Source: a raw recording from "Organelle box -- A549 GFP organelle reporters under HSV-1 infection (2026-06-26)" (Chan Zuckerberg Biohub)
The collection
Live human A549 lung adenocarcinoma cells, each well carrying one GFP-tagged organelle marker, were filmed uninfected or with mCherry-tagged herpes simplex virus 1 at MOI 3. For this marker there are 9 uninfected fields (well A3) and 32 infected fields (wells B3, C3). Fields of one well may overlap and are not independent replicates.

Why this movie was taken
It is an uninfected control field, not chosen for what it shows. Four panels show the same field. Top left: GFP-tagged SLC3A2, a plasma membrane marker, as a maximum projection that may not span the cells' whole depth. Top right: label-free phase reconstructed from brightfield, one plane. Bottom left: the virus's mCherry channel, one plane; no virus was added here. Bottom right: Hoechst (DNA), one plane. Spinning-disk confocal, 0.352 µm per pixel. Seven frames, at 0, 3, 6, 9, 12, 15 and 18 h after virus was added to the infected wells; cells can move, divide or detach unseen between frames. Fluorescence is reduced in size, with gamma 0.7 and fixed contrast; the brightest parts can saturate. Bleaching, drift and focus are uncorrected.

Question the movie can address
Without virus, what happens over 18 h to the SLC3A2 signal, cell shape, cell number and nuclei, if anything?

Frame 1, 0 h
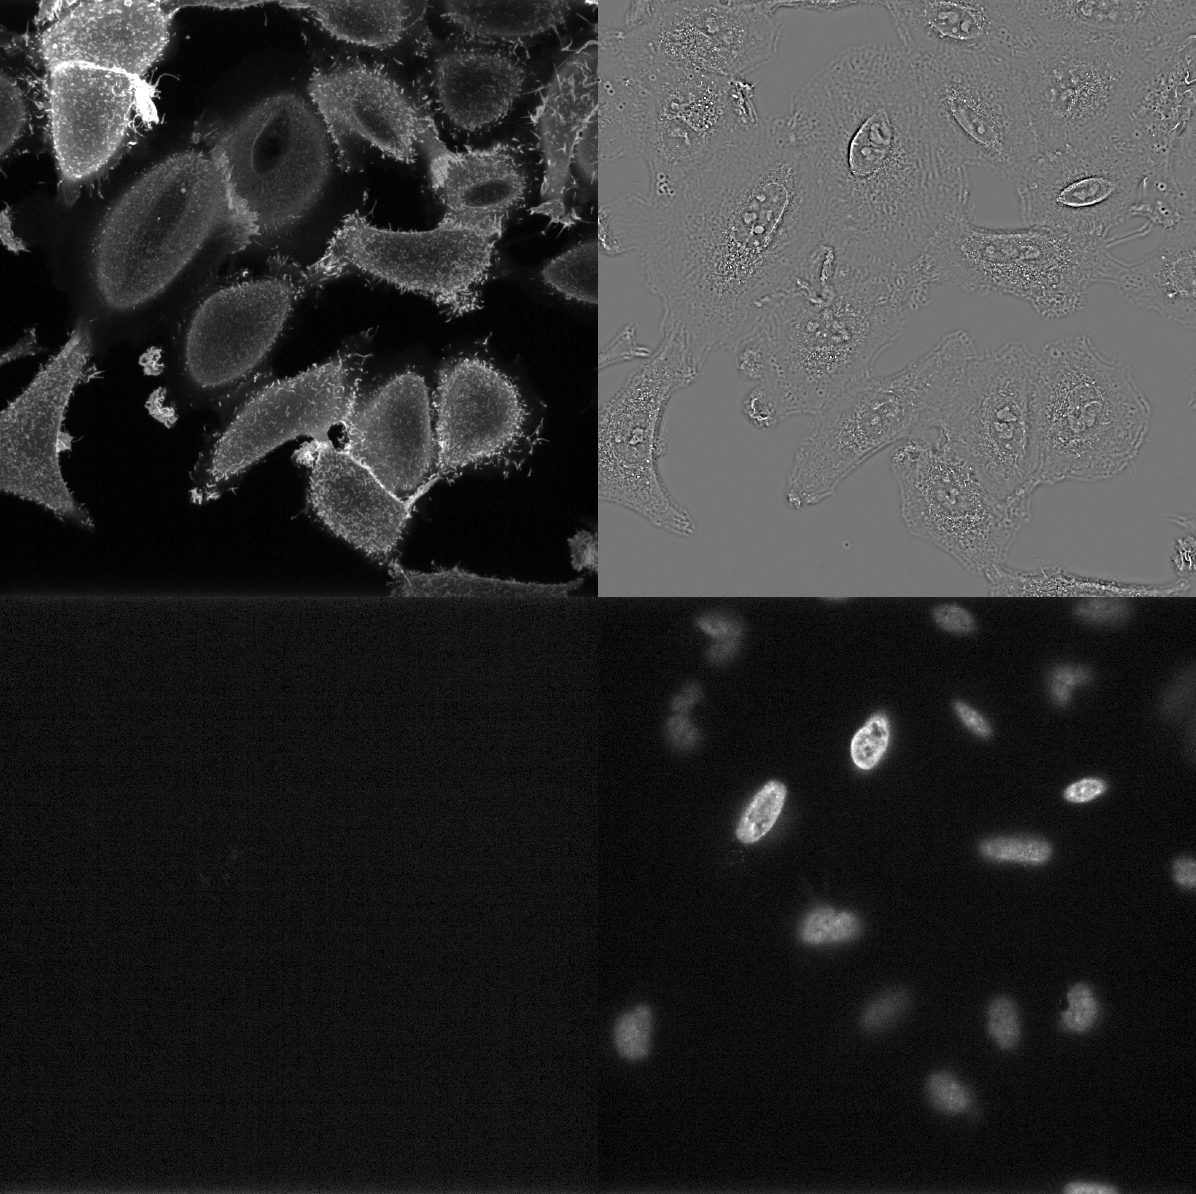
These A549 cells, a lung adenocarcinoma line, form a loose, subconfluent epithelial sheet with open substrate to spread into. Their GFP-tagged protein, SLC3A2 (CD98 heavy chain), is known to escort amino-acid transporters such as LAT1 to the cell surface and to bind β-integrins, linking nutrient uptake to adhesion. In a healthy cell its surface level reflects delivery from the Golgi balanced against endocytosis and turnover. This well received no virus, so it shows how much membrane signal, shape, cell number and nuclei change through ordinary growth, migration and imaging, against which infected wells can be judged.

At 0 h the cells appear interphase and well attached. SLC3A2 marks cell surfaces studded with short projections, probably microvilli, with longer fibres and ruffles at free edges. Touching neighbours share bright seams, where two membranes lie together and probably stand upright. The broad central cells extend well beyond their SLC3A2 outline in phase, so the projection likely misses their thin basal margins; dark ovals over some nuclei fit planes cutting through the cell body. About 19 smooth-edged nuclei, several with clear nucleoli in phase, show no condensed mitotic chromosomes; their uneven Hoechst brightness partly reflects focus. The mCherry channel is essentially empty, as expected. SLC3A2 level differs between cells, with the upper-left pair brightest.

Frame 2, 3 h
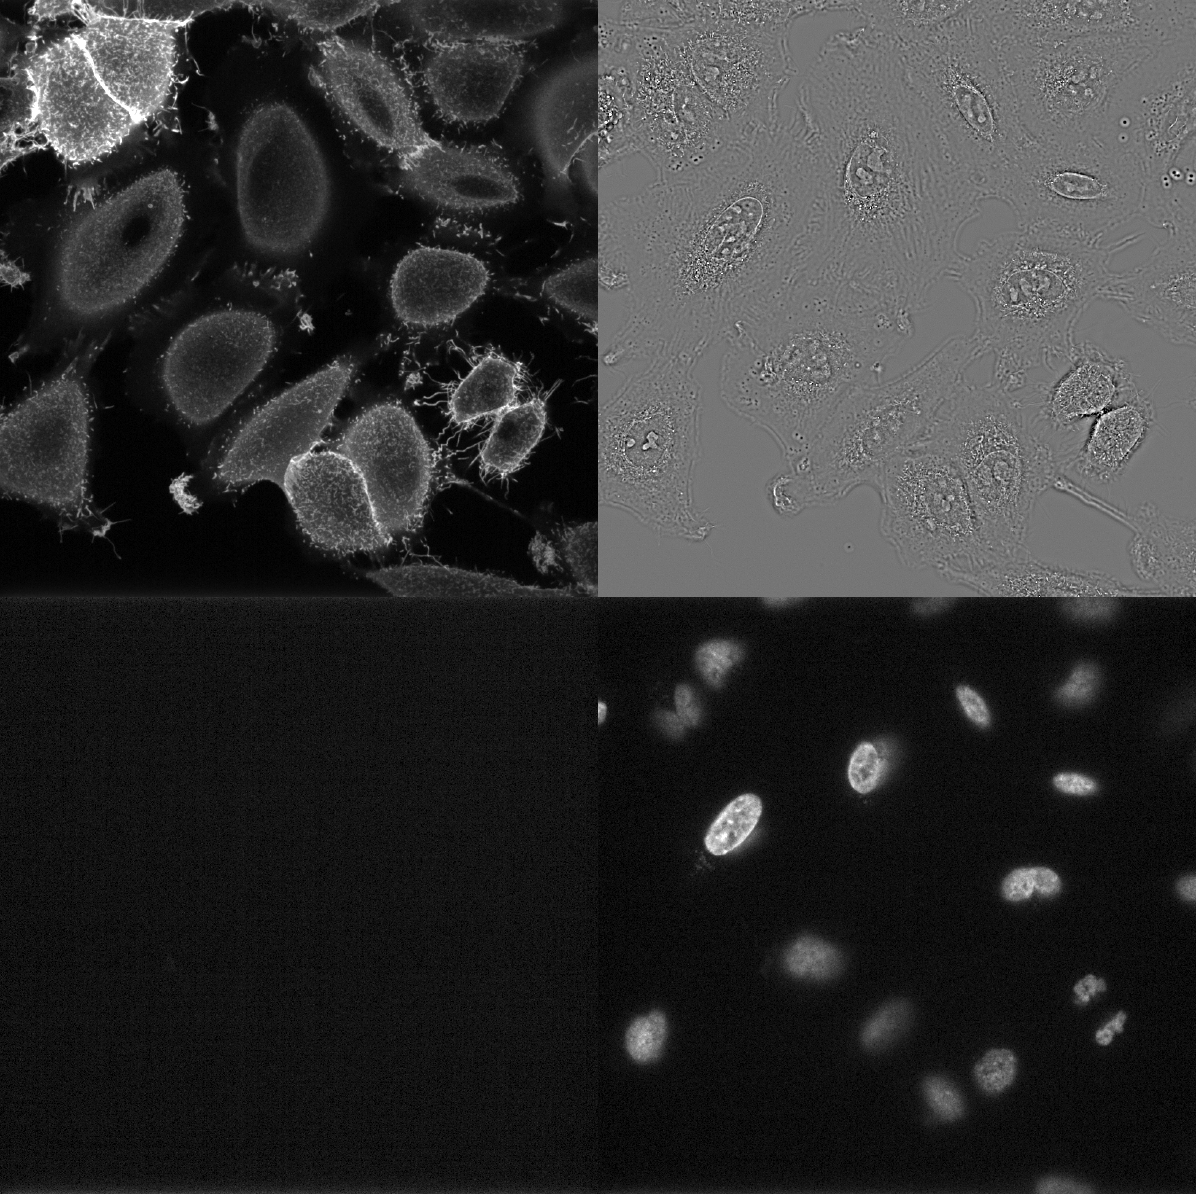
The uninfected population is cycling: the rightmost cell of the lower cluster has apparently divided. In its place sit two small, facing cells, each with a compact, lobed Hoechst-positive nucleus, as expected in late telophase or early G1 while chromatin decondenses. Mitotic rounding and furrowing fell between frames, so the parentage is inferred from position. The long SLC3A2-positive fibres around the pair are probably retraction fibres, membrane tethers left as the mother rounded up, which in other cells guide respreading. SLC3A2 also marks the daughters' contact, so their surfaces carry the protein right after division.

The others stay attached and migrate modestly. The angular cell above the daughters now has a compact SLC3A2 outline, yet in phase it remains widely spread, so this is probably a change in height or sampled depth rather than rounding up. A cell at the lower right extends a long, thin process toward the cluster, perhaps a trailing tail. SLC3A2 shows no general loss, the upper-left pair remains brightest, and mCherry stays empty.

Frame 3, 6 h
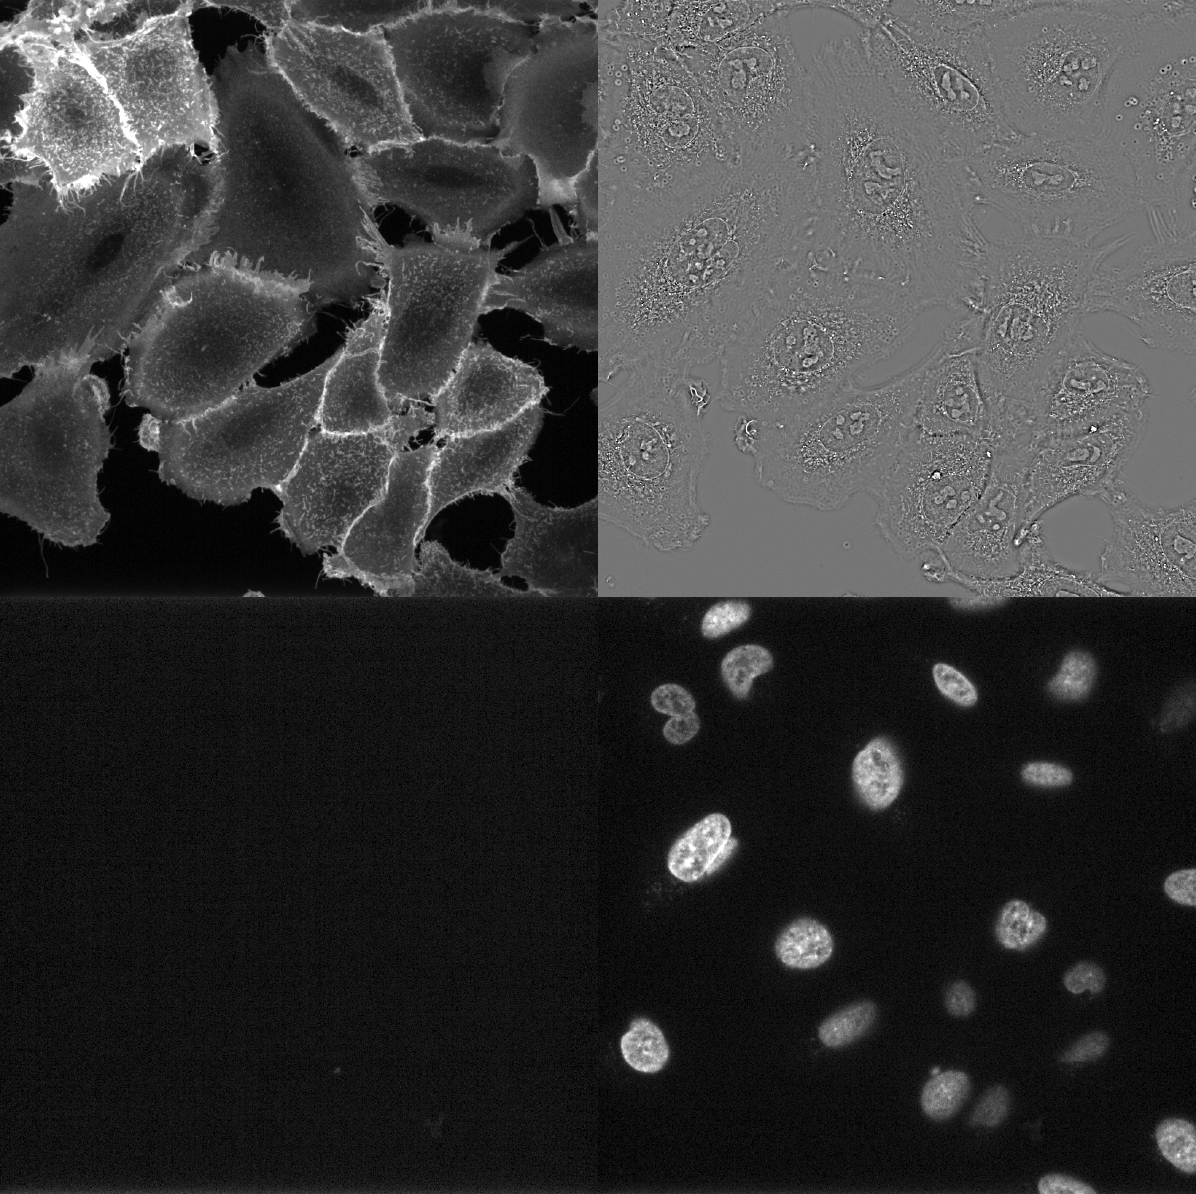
The earlier daughters have moved into interphase: they have respread beside each other, their retraction fibres are gone, and their nuclei are smoother, with nucleoli visible in phase. Their shared border remains rich in SLC3A2. A second division probably occurred in the lower cluster. Where the right-hand cell of the touching pair lay, two smaller cells with small, dim nuclei now flank its former position, taking that group from three nuclei to four; mitosis itself fell between frames.

SLC3A2 now fills broad cell margins and reveals many contacts, but most of this is probably a lower sampled depth: phase already showed those margins at 3 h, and Hoechst nuclei are sharper too. That supports the earlier reading of the compact outlines, so neither a surge in SLC3A2 nor wholesale spreading is needed. Migration is real, though: the formerly angular cell has elongated into the cluster, and the lower-right cell no longer shows its long process. The mCherry channel holds only faint specks, probably autofluorescent debris.

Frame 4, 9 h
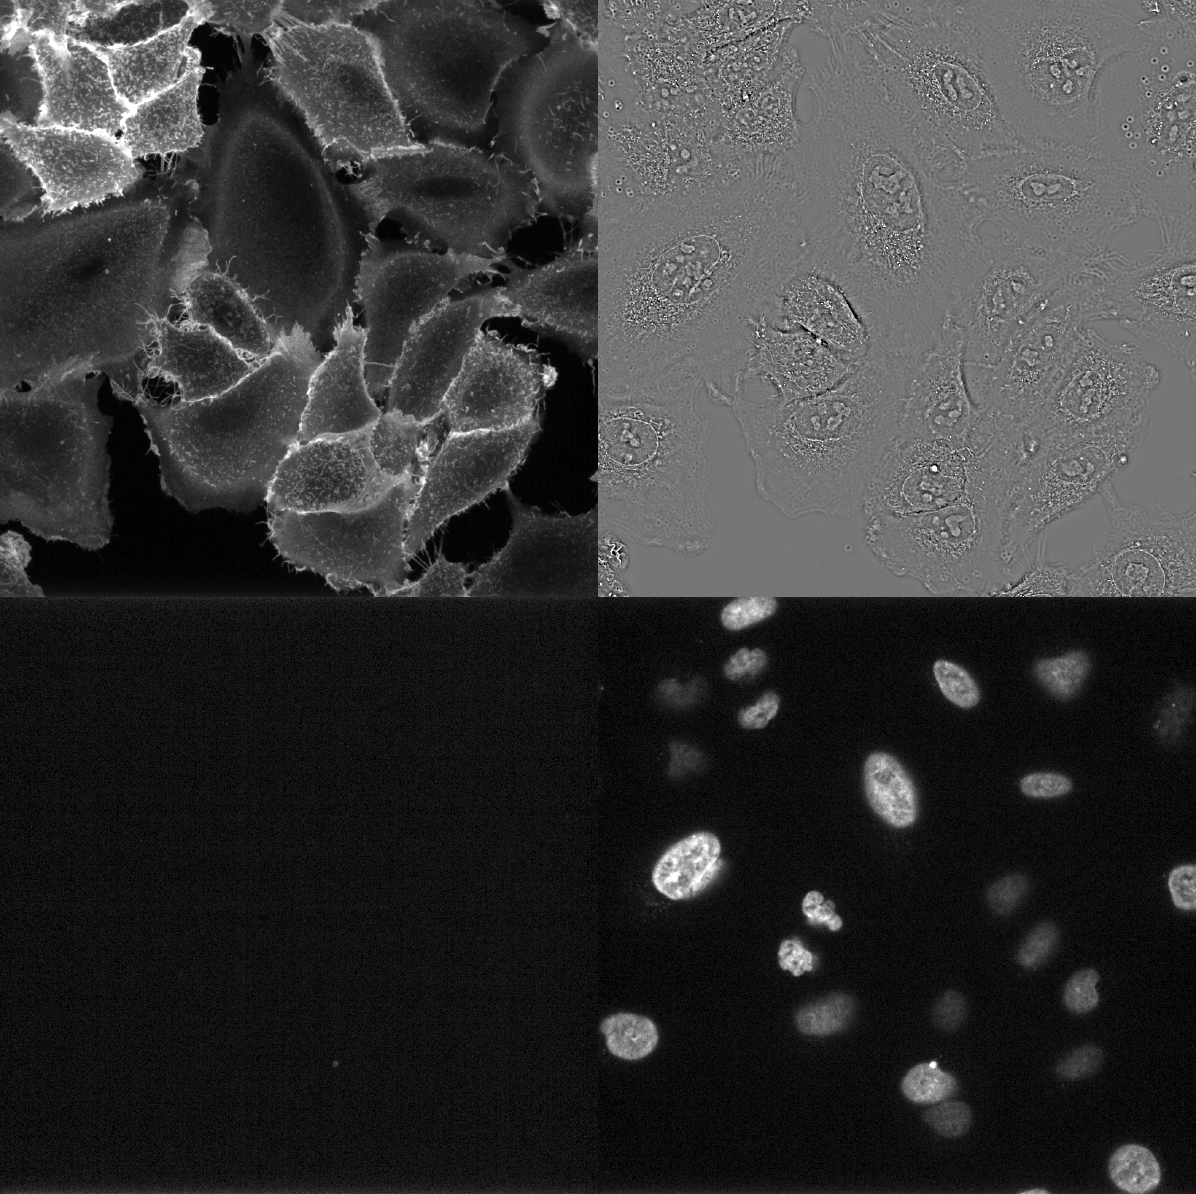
Proliferation now dominates this uninfected field: three cells, and probably a fourth, apparently divided within these 3 h, so the nuclear count rises from about 22 to 25 despite exchange at the edges. The broad cell left of the lower cluster has been replaced by two small cells with compact, lobed nuclei, probably in telophase or early G1; their summed Hoechst is close to the mother's at 6 h, as expected if its DNA was shared between them. SLC3A2-positive fibres, probably retraction fibres, still anchor them across the mother's former footprint. The elongated cell above the cluster has also become two; these daughters have smoother nuclei and are better spread, so they probably divided earlier.

Both cells of the upper-left pair have given way to a four-cell patch with four nuclei. Two of these nuclei are small and irregular, as after a recent division. The other two follow a cell whose nucleus already formed two touching lobes from 0 to 6 h, so it either divided or was binucleate and split late. All four cells remain bright for SLC3A2, as expected if daughters share the mother's membrane and keep similar expression. The neighbouring cells move into vacated space, and mCherry remains essentially empty.

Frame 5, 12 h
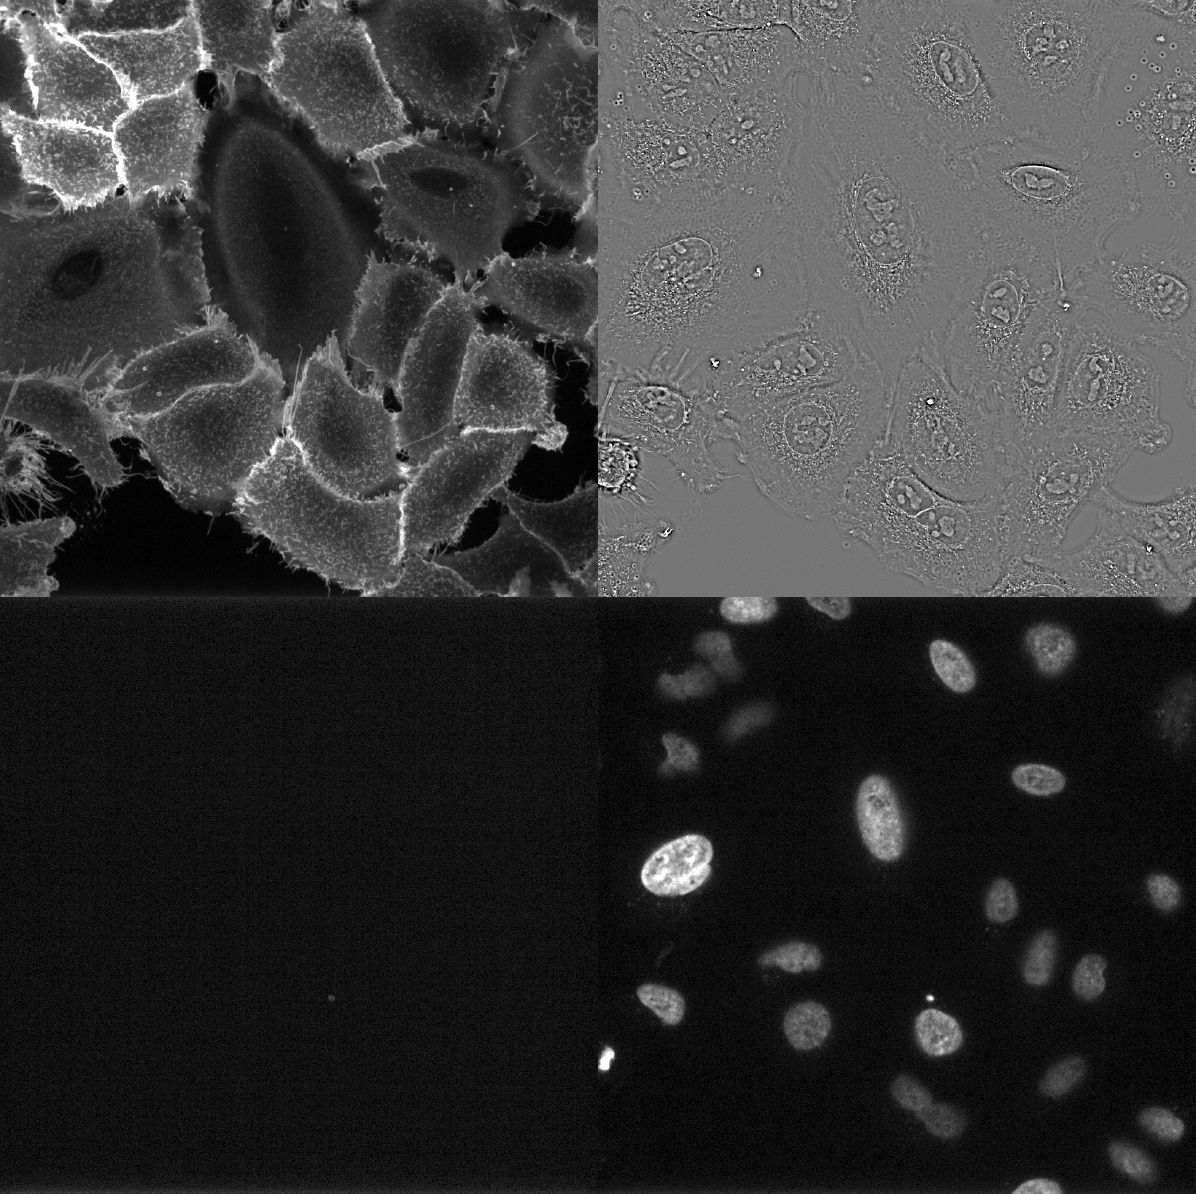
Growth continues without virus, with visible nuclei rising from about 25 to 28, partly through cells entering at the edges. At the lower right, two smaller nuclei replace one and an SLC3A2-lined border separates the cells, so a division probably fell in this interval. In the lower cluster, two sisters instead seem to have rejoined. At 9 h their small, dim nuclei lay in separate outlines on either side of a larger, brighter nucleus. That nucleus, recognisable by an attached autofluorescent particle, has now shifted into the upper sister's place, and two touching dim nuclei share one broad SLC3A2 outline. Their summed Hoechst is within about 10% of the sisters' at 6 h. Cytokinesis may have failed late, or the cells fused; overlap is not excluded.

At the left edge, a rounded cell with compact, intense Hoechst is probably in mitosis, though early apoptosis is not excluded. Its SLC3A2-positive fibres cover much of the broad left cell's former footprint, so it is probably that cell. The nucleus beside it has about half that cell's Hoechst, matching a newborn daughter. One of the newborn pair has therefore probably migrated left, leaving two nuclei where three lay.

The bright four-cell patch keeps its high SLC3A2. The large left cell now has the biggest, most Hoechst-bright nucleus, about 430 µm², suggesting high DNA content. mCherry remains essentially empty.

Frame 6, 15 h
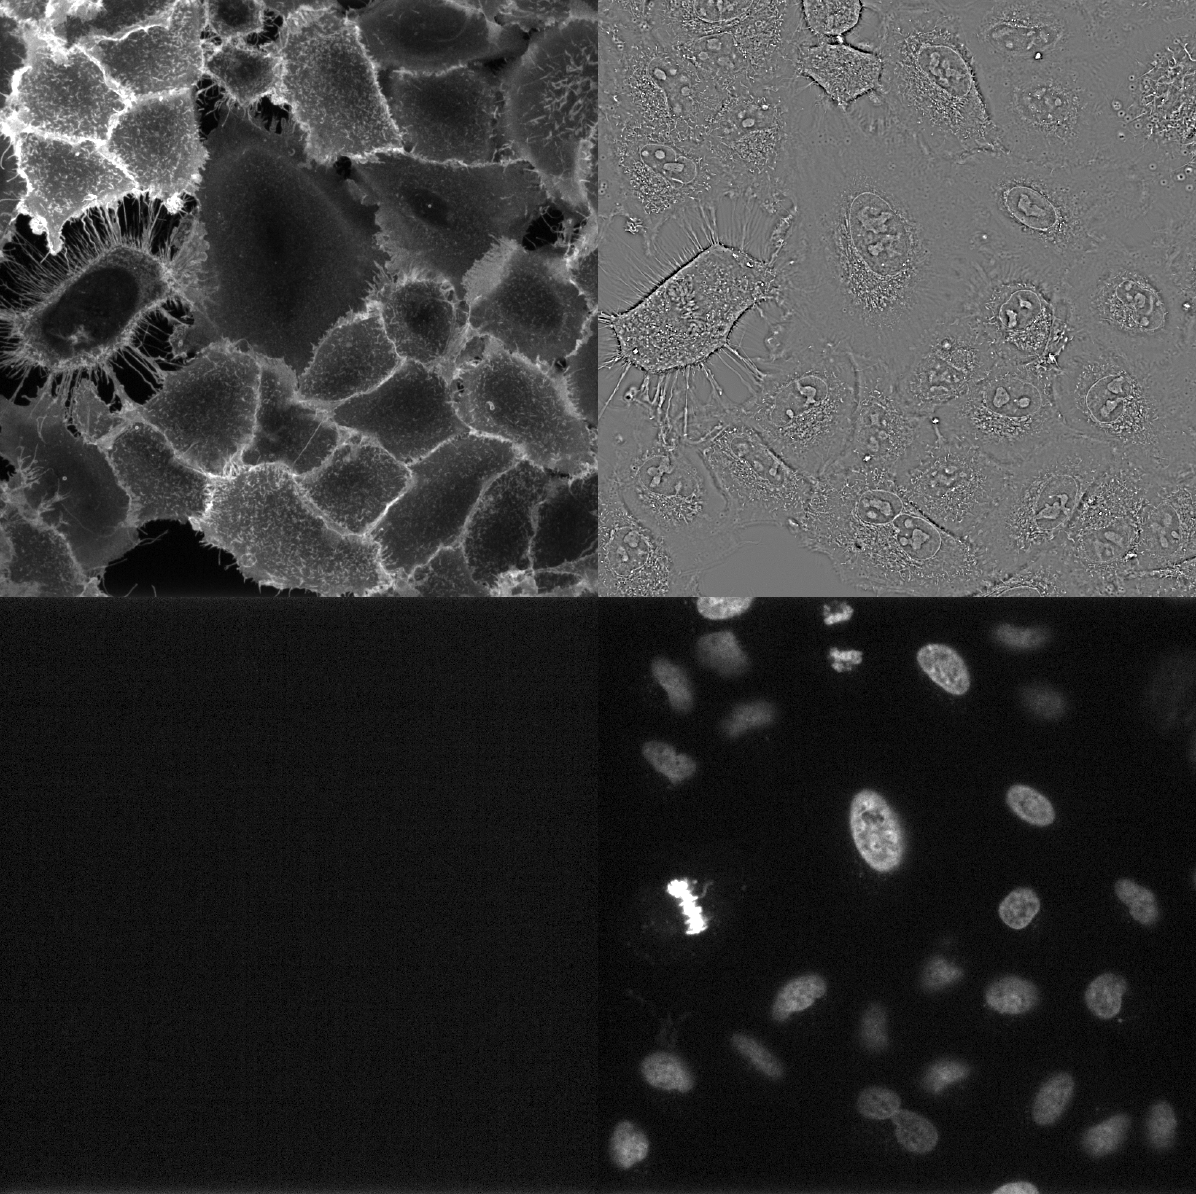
The uninfected cells keep cycling, and mitosis itself is now visible. The large left cell, whose nucleus was the biggest and most Hoechst-bright at 12 h, has condensed its chromosomes into an edge-on plate about 23 µm long, so it is in or near metaphase. It has pulled in its margins, leaving SLC3A2-positive retraction fibres on its old footprint. The plate lies across the cell's long axis, at about 80°. In other cells the spindle follows the interphase axis, through cues at retraction fibres (PMC4910015) or through cell shape and cortical signals alone (PMC7521479). The dark interior fits a section through a taller cell body, not SLC3A2 loss.

At the top edge, two daughters with condensed, facing chromatin remain joined by a narrow bridge in phase, indicating late cytokinesis. The broad cell at upper right has become two interphase cells with an SLC3A2-lined border. At least one more division probably fell in the lower cluster: its large, bright nucleus is gone, and small, dim nuclei about half its area lie around its place.

Nuclei rise from about 28 to 31, and cells crowd into the lower gap. The broad lower cell still holds two touching nuclei without an SLC3A2 border, so it is probably binucleate. The rounded left-edge cell is gone, its fate unseen. mCherry stays empty.

